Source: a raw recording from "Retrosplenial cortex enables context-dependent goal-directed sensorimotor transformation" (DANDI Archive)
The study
Thirsty head-fixed mice learn to lick for water after a brief deflection of one whisker, but only while one of two background noises plays. The authors image the left dorsal cortex and aim a blue laser at single sites to ask how context changes cortical activity from sensation to movement.

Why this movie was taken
One of many sessions, not chosen for its content; it is a calcium-insensitive control. Awake female mouse PB198, probably without ChR2, carries tdTomato (line inferred; the file says jRGECO1a), so brightness changes reflect blood, movement or stray light, not calcium. One widefield panel through the skull shows dF/F, black -0.9% to white +6.3%; no single cells. Anterior is right, lateral up, midline along the bottom; the top right corner is outside the brain. Raw pixels 27.8 µm, enlarged 2x. Four 5 s trials are joined (jumps at 5, 10, 15 s), 0.1 s per frame, with no haemodynamic or motion correction. Pink noise: whisker not rewarded. No stimulus at 1 and 11 s, whisker deflection at 6 and 16 s; no lick responses logged. Laser for 1 s from each time: off the left edge in the first three trials, at x 38%, y 31% in the fourth.

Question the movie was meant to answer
Without a calcium signal, does brightness change around the laser, whisker deflection or movements, and if so where and when?

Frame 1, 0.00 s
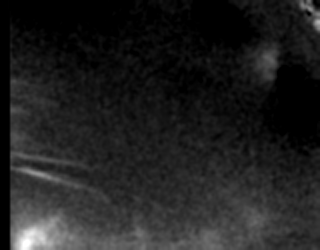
The mouse's left dorsal cortex is being filmed through the skull, from posterior and midline areas to frontal cortex. Whisker deflection normally excites barrel cortex through brainstem and thalamus, and activity can spread to secondary somatosensory and motor areas that help drive licking. Active neurons also make arterioles dilate, usually over about a second. Here tdTomato does not report calcium, so that neural sequence is invisible. Haemoglobin still absorbs the excitation and emission light, so more blood should dim the tissue and less should brighten it. The trials test what a laser pulse, a whisker deflection or spontaneous movement does to this signal; without ChR2, the laser should not drive inhibitory cells directly.

No laser or whisker event has begun, yet the cortex is not uniform. Most of it sits near baseline, while the posterior-medial corner is several percent brighter, the lateral margin is below the scale, and a frontolateral patch is modestly raised beside a region below baseline. Two thin bright streaks in posterior cortex flank a darker core, like the two sides of one light-absorbing vessel. The smooth patches could reflect brain position, uneven light or regional blood volume. One frame cannot separate these, and none of it can be read as neuronal firing.

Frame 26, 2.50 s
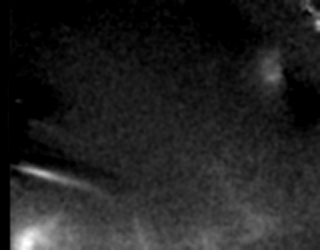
The brain and the light at its edges are shifting too fast for blood volume alone. The frontolateral patch flares beyond the scale by 0.20 s, gives way to a broad dark band by 0.80 s, fades back toward baseline by 2.10 s and darkens again in one step at 2.20 s. A second flare peaks at 2.40 s and is already shrinking at 2.50 s. The mouse was probably moving its face or body, but behaviour is not shown. The first swing precedes the 1 s laser pulse, the second follows its end by 0.4 s, and no whisker was deflected.

In posterior cortex, the lateral streak is gone by 0.10 s, leaving a bright medial side and, later, a dark lateral flank, as a vessel displaced laterally would. Tissue lateral to it is already near the bottom of the scale at 0.10 s, brightens by 0.90 s and dims by about 2% between 0.90 and 1.10 s, across laser onset. Because the first dimming preceded the laser, brain shift or moving light is likelier than a laser effect or slow dilation. The posterior-medial brightening dips briefly at 2.40 s but otherwise persists, so it is not a response to the pulse.

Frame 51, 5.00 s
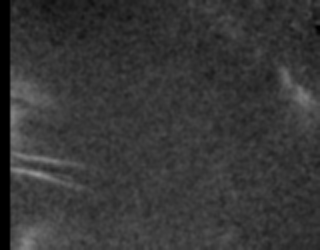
The brain probably swings through another abrupt movement, ending in a brief, nearly global dimming too fast and broad for local dilation. At 3.50 s the posterior-medial corner brightens beyond the scale while most frontolateral cortex falls below it, and light outside the brain flashes at 3.70 s. By 3.80 s most tissue has darkened, by about 1% in 0.2 s, and even the posterior-medial brightening is gone. That brightening largely returns by 4.20 s, while frontolateral cortex stays dark until about 4.60 s and then dips slightly again. The laser had been off for 1.5 s and no whisker was deflected, so spontaneous movement, with changing light, is the likelier cause. A small frontolateral flare had already peaked near 2.80 s and faded by 3.30 s.

Posterior-lateral tissue and the dark flank of the vessel recover more gradually, approaching baseline by 4.60 s. That pace could fit falling blood volume, but a vessel easing back would look similar.

The 5.00 s frame begins another trial, so its changed pattern is not a continuous response. The two bright vessel sides again appear at trial start, suggesting that the vessel is in a similar position to that in the first trial.

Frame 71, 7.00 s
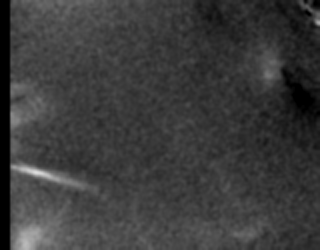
The cortex shows no focal response where barrel cortex should lie, in the lateral posterior half, after the 6 s whisker deflection; any local change stays near 0.1% or less. The large swings begin earlier: frontolateral cortex darkens at 5.30 s, brightens beyond the scale by 5.40 s and peaks at 5.50 s. The wider cortex brightens with it for one frame, dims by 5.60 s, and the flare is clearly fading by 5.80 s. A second flare starts near 6.50 s, peaks at 6.60 s and partly turns dark at 7.00 s along the same crooked border. Such fast sign reversals at a fixed edge fit movement or changing light, not dilation. The deflection or laser could have contributed to the second rise, but the earlier one weakens that link.

Between 6.30 and 6.70 s the wider cortex brightens by about 0.6%, opposite to the dimming expected from added blood.

In posterior cortex, the two bright vessel sides become one between 5.20 and 5.30 s, with a dark lateral flank by 5.70 s. That speed favours brain displacement over a change in vessel diameter.

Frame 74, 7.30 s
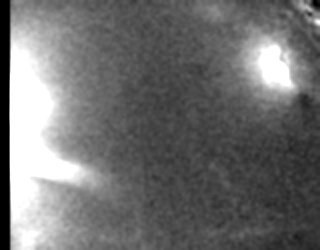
The posterior edge of the imaged cortex brightens beyond the scale at 7.30 s, the peak of a build-up in which the whole cortex took part. Most tissue jumps by about 0.7% between 7.00 and 7.10 s and stays bright to 7.30 s; the posterior edge is already about 3% above baseline at 7.20 s and saturates one frame later. That is too fast for a change in vessel diameter, and added blood should dim the tissue. Barrel cortex normally responds to a whisker deflection within tens of milliseconds, so an edge flare 1.3 s later does not fit a sensory response, and tdTomato could not report one anyway.

The frontolateral patch leads: it swings from partly dark to saturated by 7.10 s, is broadest at 7.20 s and is shrinking as the posterior flare peaks. The cortex-wide step suggests changing light, but this staggered order shows that uniform illumination is not the whole story. A movement of the mouse, shifting tissue and light together, is my best guess. Laser light from the off-field site could explain the posterior flare, but the pulse should have ended at 7 s. A tongue of the flare ends sharply along the posterior vessel, which had kept its course until 7.20 s, so a brain shift or the vessel itself may help shape that border.

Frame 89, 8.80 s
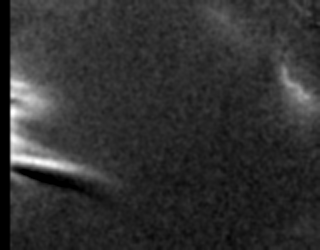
The brain probably shifts and then holds a displaced position while the light at its edges settles. In posterior cortex, the flare shrinks by 7.60 s, exposing a bright streak with a dark medial flank, and by 8.00 s finer streaks appear lateral to it. If the main streak is a light-absorbing vessel, a medial shift would darken its new position and brighten the tissue it left. The dark flank was lateral near 5.70 s, so the apparent displacement has reversed. The pair persists to 8.80 s.

Frontolateral cortex follows another course: its bright patch re-expands by 7.80 s, then collapses between 8.00 and 8.30 s to a thin, crooked line that slowly fades. Movement and changing edge light remain likelier than dilation.

The central cortex falls back near baseline by 7.60 s, too quickly and broadly for local dilation. Barrel cortex shows no distinct dimming up to 2.8 s after deflection, when sensory-evoked blood flow would typically have appeared; a small response could still be hidden.

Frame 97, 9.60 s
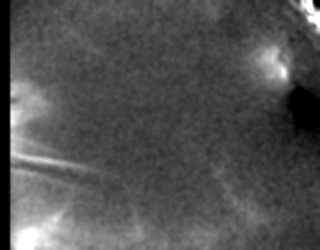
The brain holds its displaced position until about 9.50 s, then probably moves partway back within 0.1 s. The strong bright-dark pair along the posterior vessel stays nearly fixed until then. By 9.60 s it has become two thin bright edges around a faintly dark core, close to the paired streaks seen at trial starts. A vessel wall cannot relax that fast. Because each point is compared with a low reference taken over the whole recording, a vessel lying between its two extreme positions leaves both sides brighter than their reference, so a sideways shift alone can explain the pair.

The mouse probably made an abrupt movement. The posterior-medial corner dims slightly as central cortex brightens at 9.40 to 9.50 s; by 9.60 s that corner saturates and vessel-like lines appear near the midline. Frontolateral cortex splits into a bright patch beside a black one. The flare outside the brain at the same moment cannot come from cortical blood and supports movement or changing light. It comes 3.6 s after whisker deflection, with the laser off, so neither is a likely trigger.

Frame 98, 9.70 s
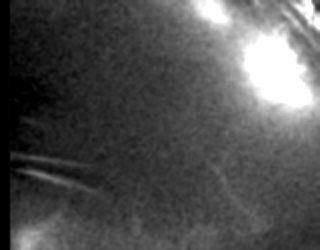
The brain or the light reaching it is still moving, so the abrupt event continues through 9.70 s. Part of the frontolateral cortex that was darker than the scale at 9.60 s is now brighter than it, a swing of over 7% in 0.1 s. The bright patch swells across that area and a second flare appears along the lateral edge. Blood cannot leave tissue that fast, and tdTomato does not report firing.

Meanwhile posterior-lateral tissue flips from bright to dark and the posterior-medial corner fades from saturation. Opposite changes at front and back suggest a tilt of brain or head, or a shifting light gradient, rather than uniform dimming. New stripes just outside the brain also point to displacement or changing light there.

Along the posterior vessel, the medial edge becomes the brighter one as the lateral one weakens around a dark core, as if the vessel had moved further laterally in this step. No laser or whisker event coincides, so a spontaneous movement remains my best guess.

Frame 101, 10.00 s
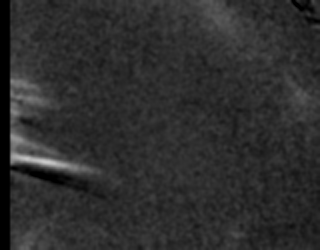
The brain or head appears to swing back within 0.1 s to the displaced state it held before 9.50 s. By 9.80 s the posterior vessel again has a bright lateral side and a dark medial one, while tissue lateral to it jumps from below the scale to saturation. That posterior flare grows through 9.90 s as the frontolateral patch shrinks and the posterior-medial corner fades.

The same order, frontolateral first and then posterior, appeared from 7.10 to 7.30 s, so a repeated movement is probable. This flare arises with the laser off, which weakens my earlier suggestion that stray laser light caused the 7.30 s flare. Neither vessel dilation nor tdTomato explains such speed.

The 10.00 s frame begins a new trial, so the flares' disappearance is not a recovery. The bright-dark pair and finer lateral streaks resemble 8.80 s, which suggests a similar displaced position; paired bright streaks are therefore not a constant trial-start state. Most cortex sits near baseline before any laser pulse.

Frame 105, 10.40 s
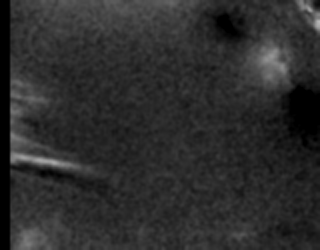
The brain holds still for about 0.3 s, then the mouse probably makes another abrupt movement. From 10.00 to 10.30 s the posterior vessel keeps its bright lateral and dark medial sides, and only a faint band along the frontolateral edge shifts slightly. By 10.40 s frontolateral cortex has split into a bright patch between two areas darker than the scale, as light outside the brain brightens too. Blood volume cannot change that fast in opposite directions side by side, and tdTomato does not report firing.

The posterior vessel's bright-dark contrast weakens in the same step and the posterior-medial corner brightens, suggesting that the brain has shifted partway toward its baseline position. The combination resembles 9.60 s but is milder, so a smaller version of the same movement is plausible, with changing edge light contributing. The laser does not start until 11 s and this trial has no whisker deflection, so neither caused it.

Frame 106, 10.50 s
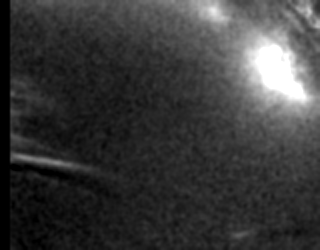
The mouse is probably still in the movement that began by 10.40 s, now in its second phase. Frontolateral cortex goes beyond the scale in 0.1 s, and both areas that were darker than the scale brighten, with a smaller flare along the lateral edge. At the same time the posterior-medial corner fades below baseline and stripes appear outside the brain. The step from 9.60 to 9.70 s followed much the same sequence, so a repeated movement now looks likelier than unrelated disturbances. Blood volume cannot reverse this fast, and the laser is still off.

The posterior vessel does not return to its 10.00 s pattern. Its lateral side stays bright, though weaker, but its dark core has moved laterally and a faint bright edge now lies on its medial side. The brain has therefore probably kept the partial shift made at 10.40 s, while a small tilt or light altered at the frontal edge drives the flare. The smooth halo around the flare suggests scattered light, but its source is not shown.

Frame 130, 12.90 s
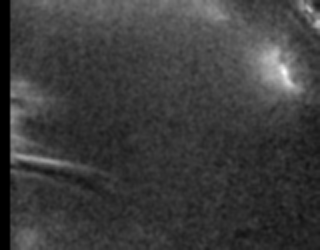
The mouse probably repeats the same movement while the brain holds the in-between position it reached at 10.40 s. The frontolateral flare fades by 10.90 s and nearly vanishes by 11.30 s. At 11.40 s it returns together with light outside the brain and a modest posterior-lateral brightening; by 11.50 s it is beyond the scale while the posterior-medial corner drops below it. It peaks at 11.60 s and is down to a thin, crooked line by 12.10 s. Stripes outside the brain accompany both flares, so they probably share a cause. The second begins 0.4 s into the laser pulse, but the first preceded it, so the laser is not required. Blood volume cannot swing this far and back within 0.8 s.

The wider cortex brightens by about 0.4% between 11.00 and 11.10 s, just after laser onset, then relaxes. Posterior-lateral cortex, nearest the laser, shows only the brief 11.40 s brightening and no sustained dimming, so no laser response stands out there.

The posterior vessel keeps a bright lateral side, a dark core and a faint medial edge throughout. At 12.90 s posterior-lateral tissue, the posterior-medial corner and the frontolateral patch brighten, probably a small new tilt or depth change.

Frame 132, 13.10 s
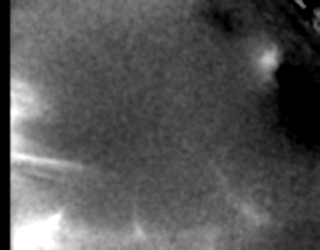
The brain or head probably rocks between two opposite positions within 0.2 s, extending the small shift at 12.90 s. At 13.00 s frontolateral cortex goes beyond the scale and the lateral edge flares, while posterior cortex dims and its vessel shows a balanced bright pair around a dark core. By 13.10 s the front has largely reversed to below the scale, the posterior edge and posterior-medial corner saturate, and the vessel's lateral side dominates again. Branched lines near the midline, probably vessels, appear too. Such front-to-back opposition fits a tilt or shifting light gradient; blood volume cannot reverse this fast, and tdTomato reports no firing.

These two states resemble 9.70 and 9.60 s, but in reverse order. I would therefore revise the idea of one repeated sequence: the movement more likely swings back and forth between similar extremes. The laser ended about a second earlier and this trial has no whisker deflection, so spontaneous movement remains my best guess.

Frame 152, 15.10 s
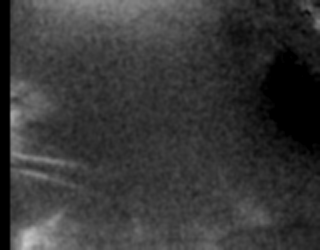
The brain probably stops rocking and settles close to the in-between position it held before. By 13.30 s the posterior flare has gone, and by 13.40 s frontolateral cortex has swung from below the scale to saturation. That patch persists at 13.80 s, then collapses to a thin, crooked line by 14.10 s. The posterior vessel keeps a stronger lateral and a weaker medial bright edge around a dark core to 14.80 s. A posterior flare was also followed by a frontolateral flare and collapse between 7.30 and 8.30 s, after a whisker deflection. With no deflection here, that earlier sequence needs no sensory trigger.

Most of the cortex then brightens by about 0.6% from 13.90 to 14.40 s, more strongly laterally, and falls back by 14.90 s, while the posterior-medial corner sinks to the bottom of the scale by 14.60 s. Blood volume leaving and refilling the tissue could contribute, but lingering tilt or light drift is as plausible.

At 15.10 s the fourth trial has begun, before laser or whisker deflection. Paired vessel edges and posterior-medial brightness reappear, as in the first two trials, so that brightness probably follows brain position more than regional blood volume.

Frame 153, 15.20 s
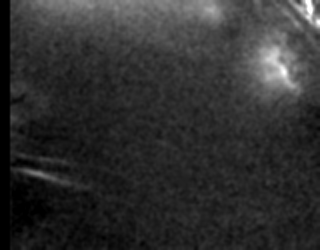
The brain or head probably rocks from one extreme of the recurring movement to the other within 0.1 s. At 15.10 s frontolateral cortex was below the scale and the posterior-medial corner bright. By 15.20 s most of that frontal area is near baseline, with a bright patch around the familiar crooked line along its lateral part, while the corner has fallen below baseline. Stripes outside the brain and a small lateral-edge flare return, as at 9.70 s. Blood volume cannot reverse this fast in opposite directions, and the whisker deflection and laser are still 0.8 s away.

Along the posterior vessel, the medial edge strengthens as the lateral one fades, which fits a slight lateral shift of a light-absorbing vessel, perhaps with tilt. The loss of the posterior-medial brightness in one step again points to brain position or light rather than blood. The 15.10 s pattern was therefore probably a moment of movement, not a resting state.

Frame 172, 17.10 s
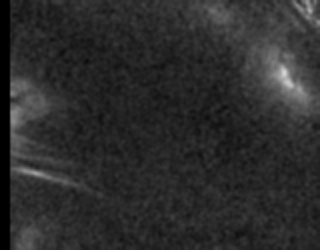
The cortex under the laser shows no local change during its 1 s pulse: tissue at the illuminated site stays within about 0.1% of its surroundings from 16.00 to 16.90 s. Without ChR2 that is expected, and it argues against a large heating or stray-light effect there. Barrel cortex shows no distinct focal response to the 16 s deflection either. Most of the cortex brightens from 15.40 to 15.90 s and then dims through 16.80 s, most along the lateral edge. Added blood could contribute to the dimming, but it starts at about stimulus onset from a level already raised beforehand, so tilt or light drift is as likely.

Frontolateral cortex peaks at 15.30 s, is almost flat by 16.20 s, starts to flare again at 16.60 s, saturates by 16.80 s and is fading by 17.00 s. The first flare precedes both stimuli, so neither is required. Flares began 0.4 to 0.6 s after laser onset in three trials, one without deflection, so a prompted movement remains possible.

The posterior vessel keeps paired edges to 16.80 s, the medial one stronger, so the pair at 15.10 s was not merely momentary, as I had implied. By 17.10 s its medial edge dominates further, suggesting a slight shift.

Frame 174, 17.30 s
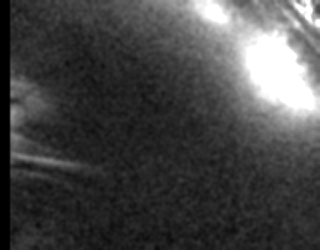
The brain or head probably rocks through both extremes of the recurring movement within 0.2 s. At 17.20 s the posterior edge and posterior-medial corner saturate, vessel-like lines appear near the midline, and part of frontolateral cortex falls below the scale. By 17.30 s the posterior flare has gone, while frontolateral cortex and the lateral edge saturate beside bright stripes outside the brain. Neither blood flow nor tdTomato can explain such rapid, opposite reversals.

The posterior vessel does not rock back: its brighter side switches from medial to lateral by 17.20 s and stays lateral at 17.30 s, although contrast weakens. A small medial shift of the brain may therefore outlast the tilt or light change.

Both deflection trials show a posterior flare 1.2 to 1.3 s after the deflection, just after the laser ends, so a prompted movement is possible. Similar flares at 9.80 and 13.10 s lacked that timing, and two trials cannot exclude coincidence.

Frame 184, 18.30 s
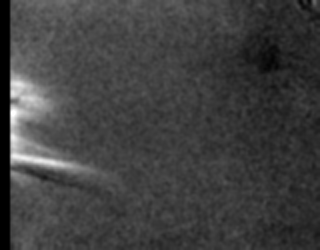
The brain probably finishes rocking and settles in the displaced position, with the medial shift outlasting the flares. At 17.50 s the posterior edge and frontolateral cortex are saturated together, so the front-to-back opposition I described is not a fixed rule, and a single tilt cannot explain everything. Sideways shift, depth change or edge light probably adds to it. The posterior flare resolves into fine streaks by 17.60 s, while the main vessel's bright lateral and dark medial sides sharpen and persist to 18.30 s.

Frontolateral cortex recovers more slowly: its flare shrinks to a faint, crooked line by 18.10 s and a small dim patch by 18.30 s. The collapse comes about 2 s after deflection, as in the second trial, which modestly strengthens the case for a prompted movement, though two trials remain few.

Central cortex, including the laser site, brightens slightly and evenly. Barrel cortex shows no focal dimming 2.3 s after deflection, so any blood response is too small to see here.

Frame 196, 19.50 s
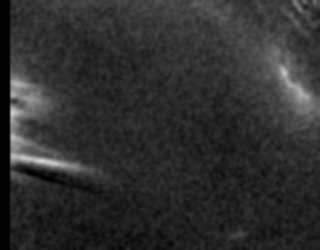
The cortex dims slowly and broadly between 18.20 and 19.30 s, by about 1%, at a pace that could fit added blood. In head-fixed mice even brief body movements can raise cortical blood volume (PMC8802326), and this dimming follows the rocking at 17.2 to 17.6 s. It does little more than cancel the brightening of the preceding seconds, however, ending near baseline. A similar rise and fall followed the rocking at 13.0 to 13.2 s. A diffuse blood response is therefore possible, but recovery from that brightening or light drift would look the same. Barrel cortex does not stand out, so a local whisker response remains unsupported.

The frontolateral dark patch deepens by 18.50 s, then fades over about 0.8 s. Its recovery could be vascular, but its quick onset favours movement or light. By 19.50 s the familiar crooked line is bright and stripes return outside the brain, too fast for blood. The posterior vessel keeps its bright lateral and dark medial sides, so this probable movement alters the frontal edge without a clear sideways shift of the brain. Laser and deflection are long past.

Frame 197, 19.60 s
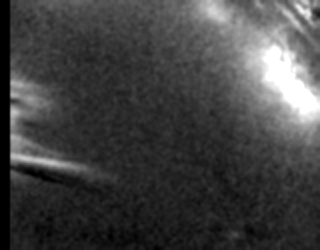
The movement that began by 19.50 s probably reaches its frontal-flare phase. Frontolateral cortex goes beyond the scale in 0.1 s, as the crooked line swells into a wide patch, mostly on its posterior-medial side. Tissue cannot lose blood that fast, and tdTomato does not report firing. A smooth halo fades into neighbouring cortex while the lateral edge flares and stripes brighten outside the brain, so scattered or shifting light at the edge probably adds to movement. That halo also hides any continuing diffuse dimming from added blood in lateral and frontal cortex.

The posterior vessel keeps its bright lateral and dark medial sides, with slightly weaker contrast, and posterior cortex neither flares nor reverses. The brain has therefore not slid far sideways; a small tilt or depth change fits better. Deflection was 3.6 s ago and the laser is off. A flare with similar timing followed the second trial's deflection, but the third trial's 10.50 s flare preceded its laser and had no deflection, so spontaneous movement remains likelier.

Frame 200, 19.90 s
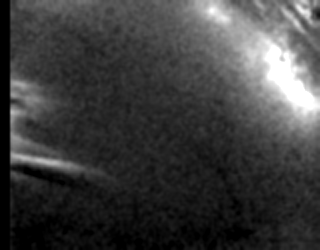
The mouse probably holds the posture reached by 19.60 s instead of rocking straight back. The frontolateral flare peaks near 19.70 s and shrinks only slightly by 19.90 s, keeping its outline, while the lateral-edge flare narrows and sharpens. The posterior vessel keeps its bright lateral and dark medial sides, and posterior cortex does not flare, so a sideways slide of the brain remains unlikely.

Medial cortex darkens modestly, mostly in the last 0.1 s, with the posterior-medial corner and midline tissue reaching the bottom of the scale. Added blood could contribute to dimming after movement, but this step is too fast for dilation alone and lateral tissue does not match it, so a tilt or light gradient fits better.

The movie ends without a distinct focal response to laser or whisker. Without a calcium signal, probable movement and edge light still produce the largest changes, frontolaterally and posteriorly. Similar changes in a calcium recording could therefore be mistaken for frontal activity.

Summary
Whisker deflection normally excites barrel cortex through brainstem and thalamus, and frontal motor areas help drive licking. Active tissue then draws blood over about a second. Here tdTomato cannot report firing, but haemoglobin absorbs its light and brain movement shifts the image of vessels and edges.

The largest changes were fast and recurrent. Frontolateral cortex flared near 0.2, 2.4, 5.5, 6.6, 7.2, 7.9, 9.7, 10.5, 11.6, 13.0, 13.6, 15.3, 16.8, 17.3 and 19.7 s, often reversing sign within 0.1 s. Posterior cortex flared near 3.5 (medial corner only), 7.3, 9.6, 9.9, 13.1, 17.2 and 17.5 s. One posterior vessel took three patterns: bright medially (most of 0.1 to 7.2 s), bright laterally with a dark medial side (7.4 to 9.5 s and after 17.4 s), and bright on both sides (most of 10.5 to 17.0 s), probably as the brain shifted between two extremes and a position in between. Brief, nearly global dimming at 3.8 s was too fast for local dilation. Slow, broad swings of under 1% or so also occurred, the last dimming from 18.2 to 19.3 s; added blood or light drift could explain them. Between flares the posterior-medial corner perhaps also fluctuated about every 0.65 s, which could be breathing or an undersampled heartbeat.

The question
Partly. Without a calcium signal, brightness does change, mostly frontolaterally, at the posterior and lateral edges and along the posterior vessel (8.80, 10.50, 19.90 s). No focal response above about 0.1% appears at the in-field laser site (16.0 to 16.9 s) or in barrel cortex after either deflection. Earlier tdTomato control mice likewise showed no clear whisker response, but some positive signals in midline and frontal regions (PMC8285666). Flares before stimuli (5.5, 10.5, 15.3 s) show that neither laser nor whisker is required, and another recording of this mouse without a laser shows similar flares and vessel shifts. Some flares nevertheless began 0.4 to 0.6 s after laser onset in three trials, so a prompted movement remains possible. Movement is inferred from displaced vessels and rapid reversals, not recorded. Four trials, with one in-field laser site, cannot separate movement, laser and edge light.

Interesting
1. The posterior vessel switches its brighter side and can hold that state for over a second (8.0 to 9.5 s). The brain may be held displaced by posture; head-fixed mice are known to rest in different postures and to push on the head bar (PMC8802326). I am fairly confident of displacement, but not of its cause. Tracking vessels in raw frames at several focal depths, with body video and muscle recording, would test this.

2. Both deflection trials show a posterior flare 1.2 to 1.3 s after deflection, then a frontolateral collapse near 2 s. The mouse may move in response to the deflection or to the laser ending. Confidence is low, because a similar sequence occurred without deflection (13.1 to 14.1 s). Many trials with face video, and deflection and laser given separately, would test it.

3. Broad brightening, then dimming, follows the rocking at 17.2 to 17.6 s and that at 13.0 to 13.2 s. The dimming could be movement-related dilation, but it mostly returns the cortex to baseline, so confidence is low. Simultaneous reflectance at haemoglobin-absorbing wavelengths, aligned to movement, would distinguish blood from light drift.

